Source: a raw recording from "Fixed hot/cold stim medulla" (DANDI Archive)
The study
The authors image live larval zebrafish while the water flowing past them is warmed and cooled, to ask how neurons of the medulla represent hot and cold stimuli. Optical planes were recorded one after another, each during its own run of the same roughly 18 min temperature sequence.

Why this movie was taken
It is one plane (index 5) of fish 72, 5 days post fertilisation, nac -/-; Elavl3-H2B:GCaMP6s, one recording of many and not selected for its content. The grey signal is nuclear GCaMP6s: each small spot is a neuronal nucleus, brighter when its neuron is active. The plane is aimed at the medulla but may include neighbouring regions; orientation may be rotated or mirrored. One panel, 171 frames, 0-1068 s, each a 6.3 s average of 15 raw frames, so fast events are blurred; 0.893 µm pixels, light smoothing, fixed contrast, no motion or bleaching correction. Approximate temperatures: start 24.8 °C; cooling 30-80 s (to 19.8); warming 80-109 s (24.8), 140-165 s (29.9) and 197-227 s (33.0); cooling 314-414 s (19.8); warming 499-544 s (24.4) and 628-664 s (31.3); cooling 735-813 s (25.7) and 869-927 s (19.2); warming 971-1012 s (27.9); cooling 1028-1053 s (25.7); warming to 28.8 at the end.

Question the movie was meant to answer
Does nuclear calcium fluorescence in this plane change with water temperature, and if so in which spots, when and in which direction?

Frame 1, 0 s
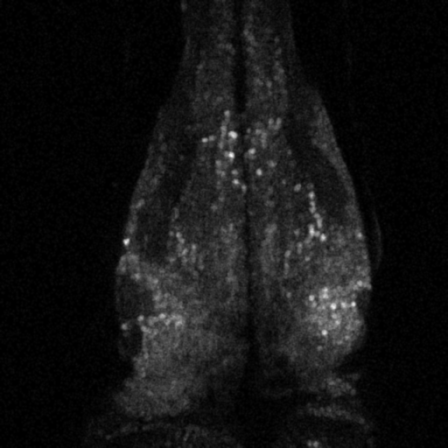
The hindbrain of a 5-day-old larva, seen in a roughly horizontal plane, has mirror-image halves on either side of a dark, nucleus-poor midline. The medulla narrows toward what is probably the spinal cord at one end and widens at the other toward probable cerebellum and the edge of the midbrain. Dark, nucleus-poor bands along its flanks are probably neuropil, where axons and dendrites meet.

In earlier larval zebrafish work, trigeminal and other somatosensory neurons detect heating and cooling and pass the signal to hindbrain circuits, which transform it into signals for temperature level or rate of change that can adjust swimming. The warming and cooling steps will test which neurons here follow such signals. When a neuron fires, calcium enters and reaches the nucleus, where H2B-GCaMP6s reports it with a delay and a decay over seconds.

At 24.8 °C, before the first cooling, most nuclei are dim. Brighter ones form a paramedian group in the narrowing medulla, lateral chains that are stronger on one side, and a dense cluster in the lateral wide region of that side. These neurons may be tonically active or responding to scan onset, but one frame cannot separate activity from higher expression, and a tilted plane could explain the asymmetry.

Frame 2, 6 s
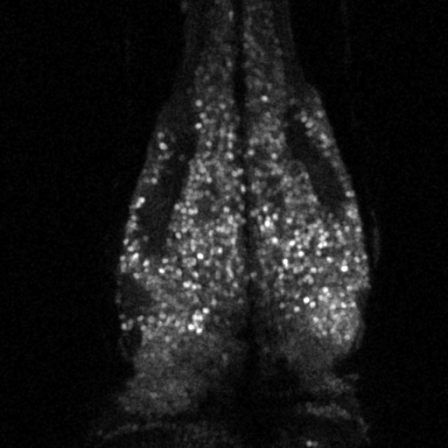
Many hindbrain neurons gain calcium at once on both sides of the midline, densest in the wide medulla and along its lateral rims, but temperature cannot be the cause because the water is still at 24.8 °C and cooling starts at 30 s. A response to scan onset or a bout of attempted swimming could raise calcium in many neurons together. A settling of the tissue in depth as recording starts could also bring different nuclei into view.

Real activation probably accounts for most of the change. The brain outline moves by less than a micrometre, and most paramedian and chain nuclei seen at 0 s can still be found in place at lower brightness, now crowded by newly bright neighbours. Some nuclei and parts of the neuropil border do differ, so a small depth change may be mixed in.

The two frames differ too much to serve as a baseline; later frames before cooling should serve better.

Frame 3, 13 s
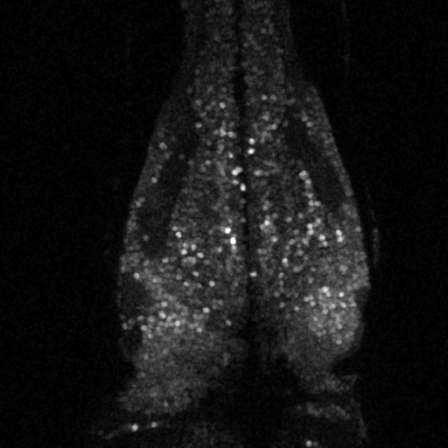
Much of the medulla's widespread calcium signal is subsiding, while a smaller set of neurons becomes active. Nuclei along both lateral rims and through the wide medulla have dimmed within one frame. Meanwhile several nuclei hugging the midline have brightened, as has a chain on the medial border of the neuropil on one side. Some of these were already faintly visible at 6 s, so the same cells probably gained calcium.

The hindbrain outline and dark neuropil bands have barely moved since 6 s, which favours real activity over a large shift in depth, though a small one could still add or remove nuclei. Firing has probably stopped in the broad population, leaving calcium to be cleared over seconds, as after a scan-onset response or a swim attempt. The dense lateral clusters near the probable cerebellum stay relatively bright, so the fall is not uniform.

The water is still at 24.8 °C, so this is spontaneous or onset-related activity, and the pre-cooling baseline is still unsettled.

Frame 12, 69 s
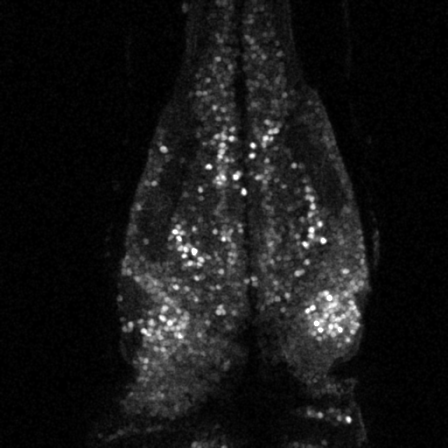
Many hindbrain neurons are probably being recruited by cooling, which began at 30 s and continues. The dense lateral clusters near the probable cerebellum are comparatively dim at 25-31 s, then gain calcium steadily from about 38 s on both sides, more strongly on one. Paramedian neurons rise gradually from about 44 s. Neurons of the narrowing medulla and more of those bordering the neuropil join at about 63-69 s, when the water is near 21 °C, which suggests a higher threshold for cold or slower accumulation of drive.

The same nuclei brighten, which argues against a simple focus change, but the whole hindbrain also slides about 3 µm along its axis as the water cools, so a linked change of depth could contribute. A gradual climb could reflect cold-level coding, sustained rate signals or slow build-up of nuclear calcium.

The lateral chains and several midline nuclei were already bright before cooling, so cold did not switch them on, although parts of the chains strengthen. A small pair of lateral nuclei fades around cooling onset, either from cold suppression or a waning spontaneous event.

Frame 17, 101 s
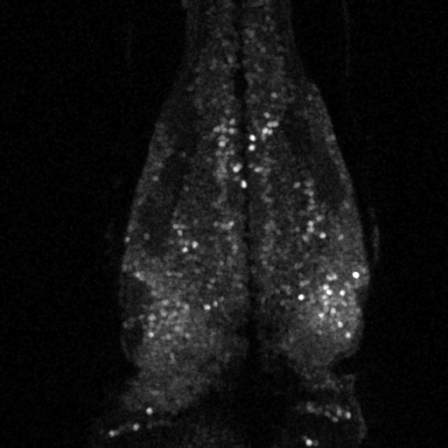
The cold-associated activity peaks around 75 s and collapses as warming begins at 80 s. Neurons of the dense lateral clusters start losing calcium by 82 s, sooner and more completely on the side with the weaker response, and the lateral chains also fade there first. Paramedian neurons hold their calcium until about 88 s, then dim, while a few nuclei beside the midline stay bright throughout.

By 88 s the water is about as cold as at 69 s, yet the clusters are already dimmer, clearly on the weaker side and slightly on the stronger. This weighs against a pure cold-level code and favours sensitivity to cooling itself, inhibition by warming, or adaptation.

A few neurons do the opposite: nuclei at the edge of the stronger cluster, and others toward the probable midbrain, become bright at 94-101 s. They are candidates for warming responses, but one rise is not enough to establish this. With the warming the hindbrain also slides back about 5 µm along its axis, roughly a nucleus width, so a change in depth may contribute to both the losses and the new nuclei.

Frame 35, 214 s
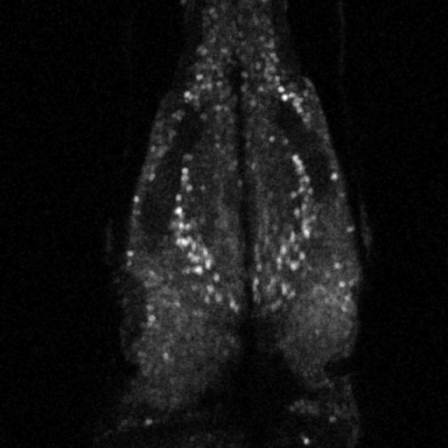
Strong heating now coincides with a large, bilateral recruitment of hindbrain neurons. At 214 s, as the water climbs from 29.9 toward 33 °C, chains of nuclei light up along the medial border of the neuropil on both sides, curving toward the midline in the wide medulla. Others brighten where the medulla meets the probable spinal cord.

This pattern was absent at 207 s, and the 140-165 s warming evoked nothing similar. Neurons may therefore respond near a hot threshold, or fire with a heat-triggered swim attempt, which hot water is known to promote in larvae. Smeared nuclei show that the animal moved, so a depth change may add some nuclei. However, neurons in two other planes of this larva, recorded in separate runs, are also recruited at this phase, which favours real activity.

Before this, compact lateral groups stayed active from 119 to 195 s across both temperatures, while paramedian neurons generally dimmed. The warming candidates gain support: a pair of nuclei at the outer edge of the stronger cluster brightened briefly around 144-157 s, during the second warming, and one did so again around 207 s, during the third, before dimming. This fits a transient response to rising temperature.

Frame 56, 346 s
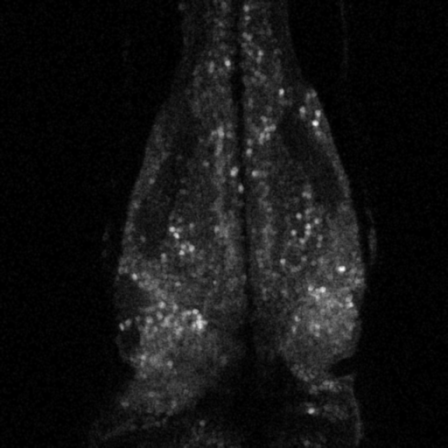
Renewed cooling is probably beginning to re-engage the dense lateral clusters near the probable cerebellum. They gain calcium modestly on both sides by 327-346 s, after cooling began at 314 s. The water is still about 30 to 28 °C, hotter than the starting level, so the neurons probably signal falling temperature or relief from heat rather than absolute cold. Some cells were ahead of the stimulus: a compact medial knot was bright by 258 s, and a few nuclei in the opposite cluster by 302 s.

The long bilateral chains of 214 s faded gradually, mostly by 239-251 s, though the water stayed near 33 °C. That argues against a sustained hot-level signal and fits a transient response or swim-related firing, with calcium clearing over tens of seconds.

A related bilateral border pattern flared again at 314-320 s, without any warming, in a frame smeared along the body axis. Movement therefore accompanies this burst, and a swim attempt probably recruits at least some border neurons without rising temperature. It came just as cooling began, so a response to that change is also possible.

Midline and paramedian neurons brighten slightly from 276-302 s, before cooling, then strengthen. Spontaneous activity, adaptation to heat or slow drift could explain that early start.

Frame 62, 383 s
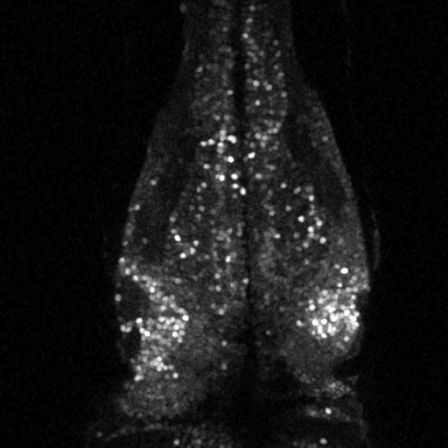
Continued cooling drives the dense lateral clusters near the probable cerebellum into strong bilateral activity. From 364 to 383 s, as the water falls from about 26 to 24 °C, the same nuclei brighten steadily in place. The side that responded more weakly in the first cooling now matches the other. Paramedian neurons of the narrowing medulla also gain calcium, mostly by 371 s, again echoing the first cooling. The water is now close to its starting temperature, at which these clusters were dim, so absolute temperature alone cannot explain their activity. Sensitivity to falling temperature, or to the drop from a hot adapted state, fits better, with slow nuclear calcium build-up probably adding to the climb.

Between 352 and 364 s, many scattered nuclei sharpen across the medulla while the medial knot and a group at one lateral rim fade. This simultaneous exchange suggests a small depth shift, so those gains and losses are weak evidence for temperature responses.

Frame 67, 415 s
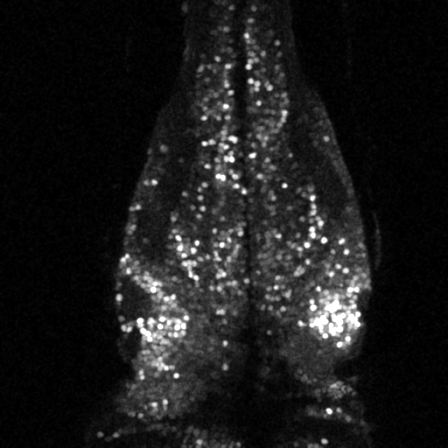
The final stretch of cooling, from about 24 to 19.8 °C, drives the dense lateral clusters higher and recruits a second population deeper in the hindbrain. The clusters climb steadily, but one side pulls ahead, so the match seen at 383 s was temporary; at its centre, nuclei now approach the display limit.

The second population joins later, from about 396 s and clearly by 402-408 s, as the water passes 22 to 21 °C. Neurons along the medial border of the neuropil and in columns beside the midline of the wide medulla gain calcium on both sides, as do more neurons in the narrowing medulla. Similar neurons joined near 21 °C in the first cooling. Their delay could reflect a higher threshold for cold or accumulated drive from earlier-responding cells.

Many of these nuclei were faintly visible beforehand and few others fade, which favours recruitment over a depth shift, though a small one could contribute. Their border nuclei are mostly not the ones that lit up at 214 s: the two sets coincide no more than chance placement would. Neighbouring cells there probably serve heat and cold separately, unless temperature-linked drift has swapped the cells in view. With cooling now ending, the coming cold period can separate cold-level from cooling-rate signals.

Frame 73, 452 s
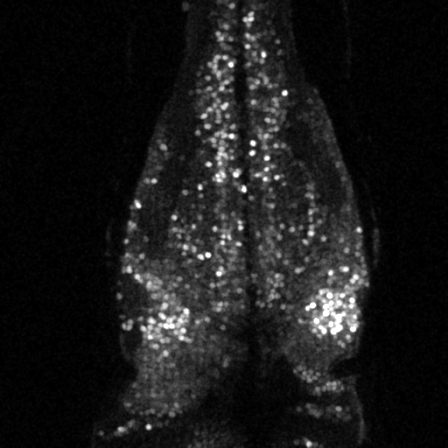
Cold itself now appears to sustain part of the response. Rapid cooling ended at 414 s and the water has since drifted only slightly, from 19.8 to about 19.3 °C, yet neurons of the dense lateral clusters stay bright on both sides at 452 s, only modestly dimmer than at 415 s. That is probably too long for nuclear calcium left over from cooling, so they likely still fire. This weakens the earlier pure cooling-rate reading; cold level combined with rate sensitivity or slow adaptation fits better.

The second population behaves differently. Neurons along the medial border of the neuropil lose calcium gradually from about 427 s, although a few nuclei there persist, consistent with a more transient response to late cooling or arousal. Neurons in the narrowing medulla stay active longer, still strengthening on one side to 446-459 s and holding near their peak on the other, perhaps integrating sustained cold input.

Nuclei also vanish from the probable cerebellum on one side while others appear near the probable midbrain edge, so slow depth drift probably contributes to these gains and losses.

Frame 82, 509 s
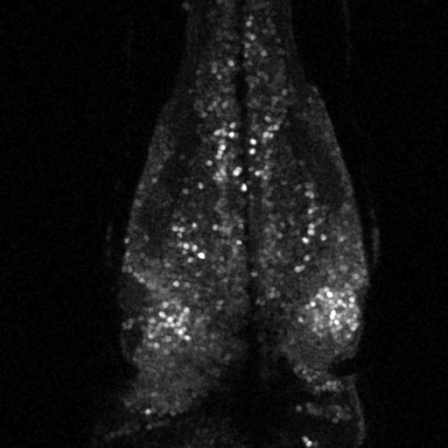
Cold-driven activity is adapting even though the water keeps drifting slightly colder, to 18.6 °C. Neurons of the dense lateral clusters lose calcium gradually, most clearly on the stronger side by 490 s, before warming starts at 499 s. Activity that falls while temperature still edges down cannot be a pure cold-level signal. A strong response to cooling with a slowly adapting cold component fits better. Fatigue of sensory input or growing inhibition could both produce this decline.

Neurons in the narrowing medulla fade further, starting around 465-477 s, which weakens my suggestion that they integrate sustained cold. The clusters dim a little more by 503-509 s, but the water has warmed only about 1 °C, so this cannot yet be separated from the ongoing decline.

A few midline nuclei stay bright throughout, and some at the medial neuropil border persist or strengthen, arguing against general bleaching. The hindbrain outline is stable, but nuclei lost from one lateral rim may reflect slight depth drift.

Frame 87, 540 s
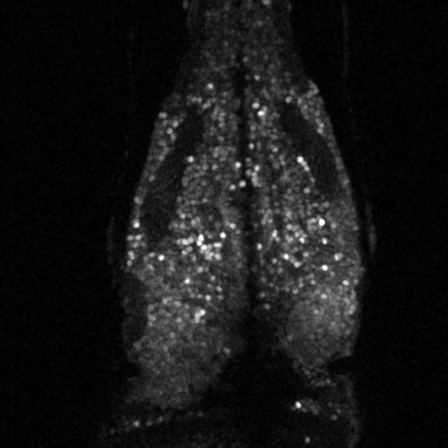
Warming probably switches off the cold-associated drive. As the water rises from about 21 to 23 °C, neurons of the dense lateral clusters lose calcium on both sides between 515 and 528 s, leaving only a few bright nuclei on the stronger side. This is faster than their decline in steady cold and repeats the collapse during the first warming. Loss of cold input or active inhibition could cause it. Medial neuropil-border and midline neurons dim too, and the hindbrain slides about 3 µm along its axis, so focus drift may add to the fall.

At 534 s nuclei smear along the body axis, indicating movement, perhaps a swim attempt. By 540 s many neurons are bright across the wide medulla and lateral rims. Most paramedian and midline nuclei seen at 528 s remain in place, so a depth change alone cannot explain this burst; rewarming or the swim attempt probably made these neurons fire. Bursts in another plane of this larva, and in another larva, at the same phase favour a response to rapid rewarming over coincidence.

Most of these neurons differ from the border chains of 214 s, so their firing near 24 °C does not undermine a hot threshold for those chains.

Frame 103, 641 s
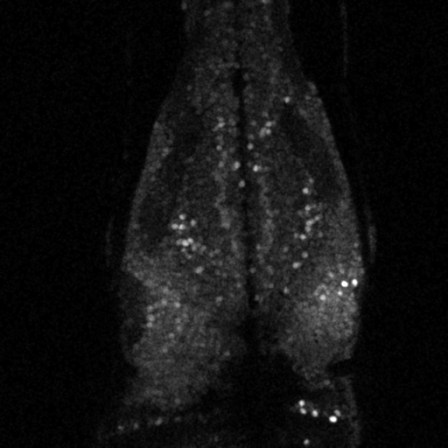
The broad activity of 540 s subsides within about 12 s, falling by roughly half per frame and gone by 553-559 s. That is a plausible pace for nuclear calcium clearing after a brief bout of firing. With the water drifting only from 24.4 to 25.4 °C, the dense cold-responsive clusters stay mostly dim, consistent with their drive having ended.

Compact bilateral groups beside the neuropil instead stand out by 559 s, remain strong to about 591 s, then lose calcium slowly. Similar groups followed the first rewarming, so they may signal relief from cold with slow adaptation, or persistent activity after a swim attempt.

Paramedian neurons brighten gradually to 609-622 s at nearly steady temperature, so cooling is not required for their activity. They dim from 628 s as warming starts.

Two nuclei at the outer edge of the stronger cluster become very bright at 634-641 s, within seconds of warming onset. These same two brightened around 151 s, and one also around 207 s, so they are now good candidates for neurons driven by rising temperature. Nuclei near the probable midbrain also brighten, but that group was already bright at 559 s, and the plane shifts with warming, so their case is weaker.

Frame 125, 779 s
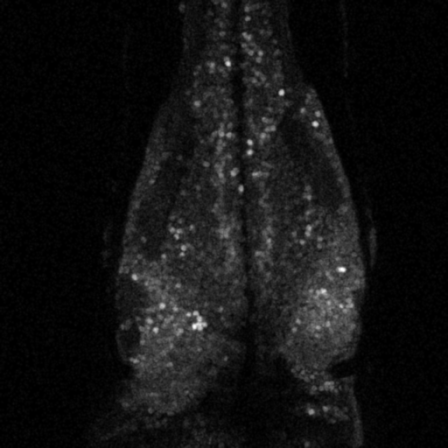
Heating recruits the medial neuropil-border neurons again. From 660 s, as the water nears 31.3 °C, chains of nuclei are intensely active on both sides, curving toward the midline as at 214 s, and neurons in the narrowing medulla join. About half of the brightest border nuclei coincide with those of 214 s, far more than chance. Many then dim through 685 and 710 s while the water stays hot, as expected when firing wanes and calcium clears. A transient heat response, perhaps with a threshold near 30 °C, or a heat-triggered swim fits best. The two outer-edge warming candidates, bright at 641-653 s, fall sharply by 660 s, so they do not track heat level. The compact groups beside the neuropil outlast the chains, then fade by 779 s.

Cooling from 735 s lifts the dense lateral clusters a little on both sides by 779 s, at about 28 °C, from their low hot level to about what they showed during the 24-25 °C period. This supports release from heat or sensitivity to falling temperature, but the response is modest. The medial knot was already visible at 735 s, so cooling may strengthen rather than start it.

At 754 s a brief smear along the body axis accompanies scattered brightening, probably another swim attempt. Neurons toward the probable spinal cord appear between 754 and 779 s, so that movement may contribute.

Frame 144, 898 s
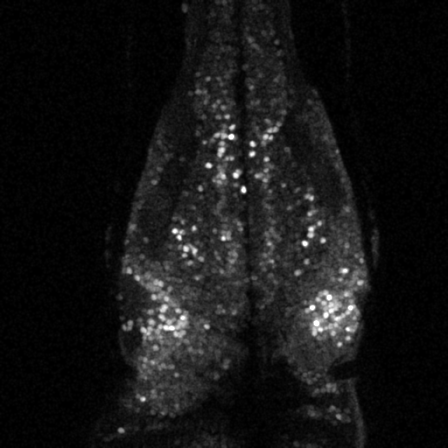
Renewed cooling strongly drives the cold-associated network for a fourth time. When the rapid fall ended near 25.7 °C at 813 s, neurons of the dense lateral clusters stayed moderately active and dimmed a little by 842 s. They climb again by 880 s, after cooling resumed at 869 s, and are intensely bright on both sides at 898 s, near 22 °C. The pause and restart support sensitivity to falling temperature, but this cooling is both faster and colder than the last, so rate and level remain mixed.

Midline and paramedian neurons, bright by 817 s, stay active through the pause, so they probably carry a slower or persistent signal, and more of them join by 898 s. The compact groups beside the neuropil also intensify between 880 and 898 s, which weakens my suggestion that they signal relief from cold.

The medial knot and nuclei toward the probable spinal cord are largely lost by 817 s as paramedian nuclei sharpen, so slight depth drift may contribute to that earlier exchange.

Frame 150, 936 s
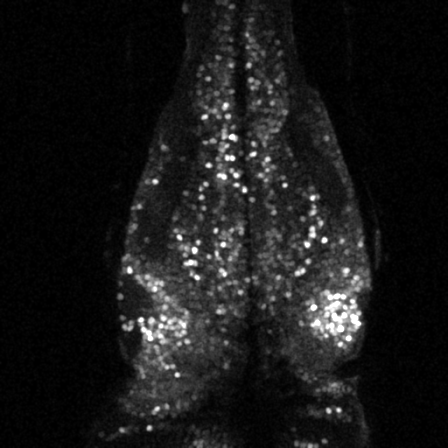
Deep cold is recruiting the second population again, on top of the dense lateral clusters. As the water falls from about 22 to 19 °C, the clusters near the probable cerebellum gain calcium on both sides, and one side pulls ahead to the display limit, as it did at 415 s. Neurons along the medial border of the neuropil and beside the midline of the wide medulla start rising by about 898-905 s and brighten progressively to about 924 s, many of them in place. Over half of the brightest border nuclei coincide with those recruited by the second cooling, and as many with those of the first, so this is a repeatable cold-activated set.

These neurons join near 22-21 °C in all three deep coolings, but about 35, 80 and 30 s after cooling began or resumed. That favours a cold threshold over a fixed build-up time, although the earlier cooling to 25.7 °C may have primed them. Neurons of the narrowing medulla follow, extending toward the probable spinal cord by 930-936 s.

Cooling ended at 927 s, too recently to separate sustained firing from lingering nuclear calcium. Nuclei sharpening toward the spinal cord while others disappear from the probable cerebellum suggest some depth drift.

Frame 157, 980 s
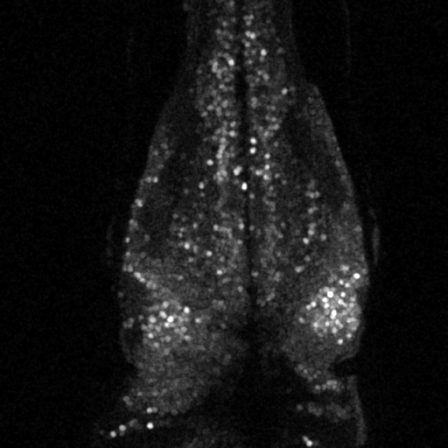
The cold network holds through the 19 °C plateau, then starts to shut down as warming begins at 971 s. Neurons of the dense lateral clusters remain strongly active on both sides to 967-974 s, about 40 s after cooling stopped and only moderately dimmer. This repeats the earlier cold period and supports a sustained, slowly adapting cold component. By 980 s, when the water has warmed only about 1 °C, to about 20 °C, both clusters have dimmed more sharply. A loss this early suggests that the onset of warming, through lost cold drive or active inhibition, matters more than the temperature reached.

Neurons along the medial neuropil border again give the more transient response, losing calcium gradually from about 949 s while the water is still cold. Neurons of the narrowing medulla stay active longer, some standing out more by 955-967 s, then dim with the clusters.

A shift between 949 and 955 s changes which nuclei are visible, so individual gains there are uncertain. The 980 s dimming is widespread, so slight defocus or warming's effect on the indicator may add to it, but one midline nucleus stays bright throughout.

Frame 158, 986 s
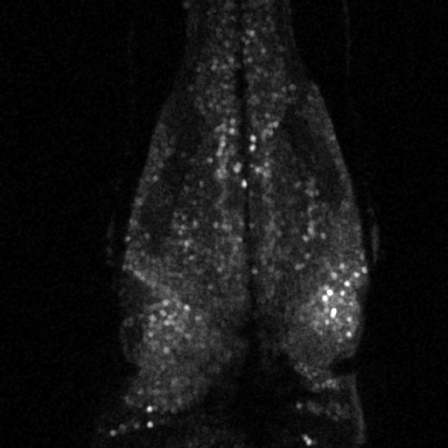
Warming is now rapidly shutting down most of the cold network. As the water passes 21 to 22 °C, neurons of the dense lateral clusters lose about as much calcium in this one step as they did during the whole preceding plateau, so firing has probably fallen abruptly, leaving nuclear calcium to clear. The weaker side falls to a dim group. On the stronger side many nuclei drop out, but several in the core and along the outer edge stay near the display limit, so the cluster is probably a mixture of cells with different temperature dependence or calcium clearance.

Neurons of the narrowing medulla and scattered nuclei in the wide medulla dim too, while a few midline nuclei persist. This selectivity argues against defocus or a thermal effect on the indicator as the whole explanation, though a slide of 1-2 µm along the body axis in this step may contribute.

One nucleus at the outer cluster edge and one near the probable midbrain brighten slightly, in the regions of the earlier warming candidates.

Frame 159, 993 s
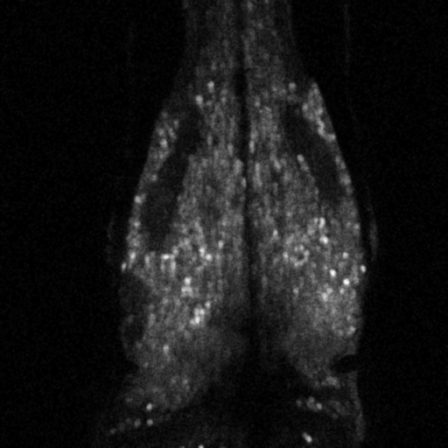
The larva has probably made a movement, perhaps a swim attempt, as warming carries the water through about 23-24 °C. Many nuclei are smeared along the body axis, more than in any other frame, so single cells cannot be followed. The midline and cluster-core nuclei that were brightest at 986 s lose about half their contrast, much of which smearing could explain, so this does not show that firing stopped.

At the same time calcium rises broadly across the wide medulla and lateral rims, including a ring of nuclei on one side. The sharper neuropil borders and wider midline gap suggest that a different depth is partly in view, but a broad response to rewarming or swim-related firing probably also contributes.

A few nuclei at the outer edge of the stronger cluster and near the probable midbrain stay visible close to their earlier positions.

A similar disturbance came at 534-540 s, also near 24 °C during rewarming from deep cold. Another plane of this larva, in its own run, bursts during both rewarmings, slightly later in the second. Coincidence is therefore unlikely. Rapid rewarming probably evokes a broad hindbrain response, with or without movement.

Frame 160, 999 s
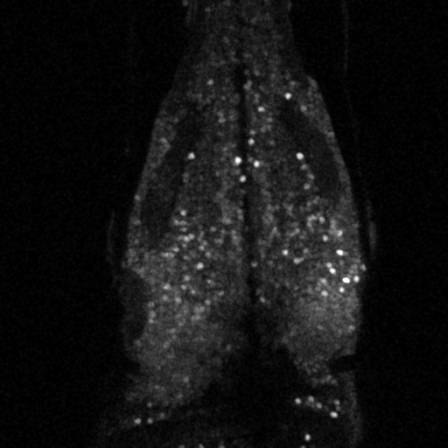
The larva is still again after the probable swim attempt: nuclei are round rather than smeared, and the broad signal along the lateral rims has faded. The brain has not returned to its earlier position, however. With the warming it has slid about 4 µm further along its axis than at 986 s, so a different depth may still be in view. Several bright nuclei again flank the midline, and some match cells seen before the smear, so smearing explains part of their apparent loss, while reduced firing may explain the rest.

At about 25 °C, most of the dense lateral clusters are now dim, consistent with cold drive ending. A few neurons at the outer edge of the stronger cluster are near the display limit, close to the pair that brightened around 151 and 634-641 s during earlier warmings. This repeat makes a warming response in these cells fairly convincing. Several nuclei near the probable midbrain also look brighter, with sharper focus contributing.

A bilateral pair at the medial neuropil border also stands out, with a weaker chain trailing from one member. These could be mirror-image neurons driven by warming or the movement. Of the ring, only a few nuclei remain bright.

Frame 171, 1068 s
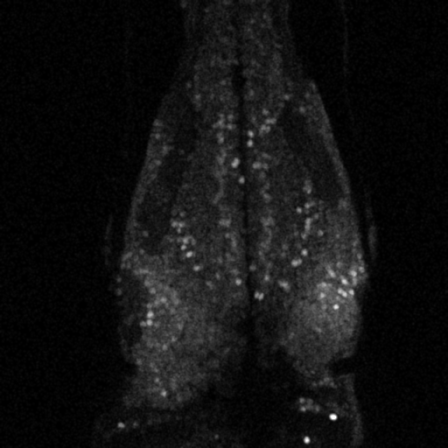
Brief cooling from 27.9 to 25.7 °C, then warming, ends the recording with two small opposite responses. During the cooling the dense lateral clusters regain a little calcium on both sides, from about 1024 to 1049 s, as expected of cold-responsive neurons. On rewarming the weaker side declines again. On the other side individual nuclei along the outer part keep brightening to 1068 s, and with two very bright nuclei near the probable midbrain they fit the warming candidates better.

Depth limits that reading. The hindbrain slid about 6 µm along its axis between 1005 and 1049 s and part of the way back by 1068 s, so different cells may have entered the plane. After 999 s the bright nuclei at the cluster edge and midline faded together by 1011 s. That pace, about half per frame, is similar to the decay after the 540 s burst, so waning activity could explain it as well as displacement. Similar midline nuclei return near their old positions by 1049-1068 s.

Compact bilateral groups beside the neuropil were strong from 1011 to 1043 s, then faded. They again follow rewarming from cold, consistent with a slow after-response or with the swim attempt. The ring seen at 993 s was probably part of one group.

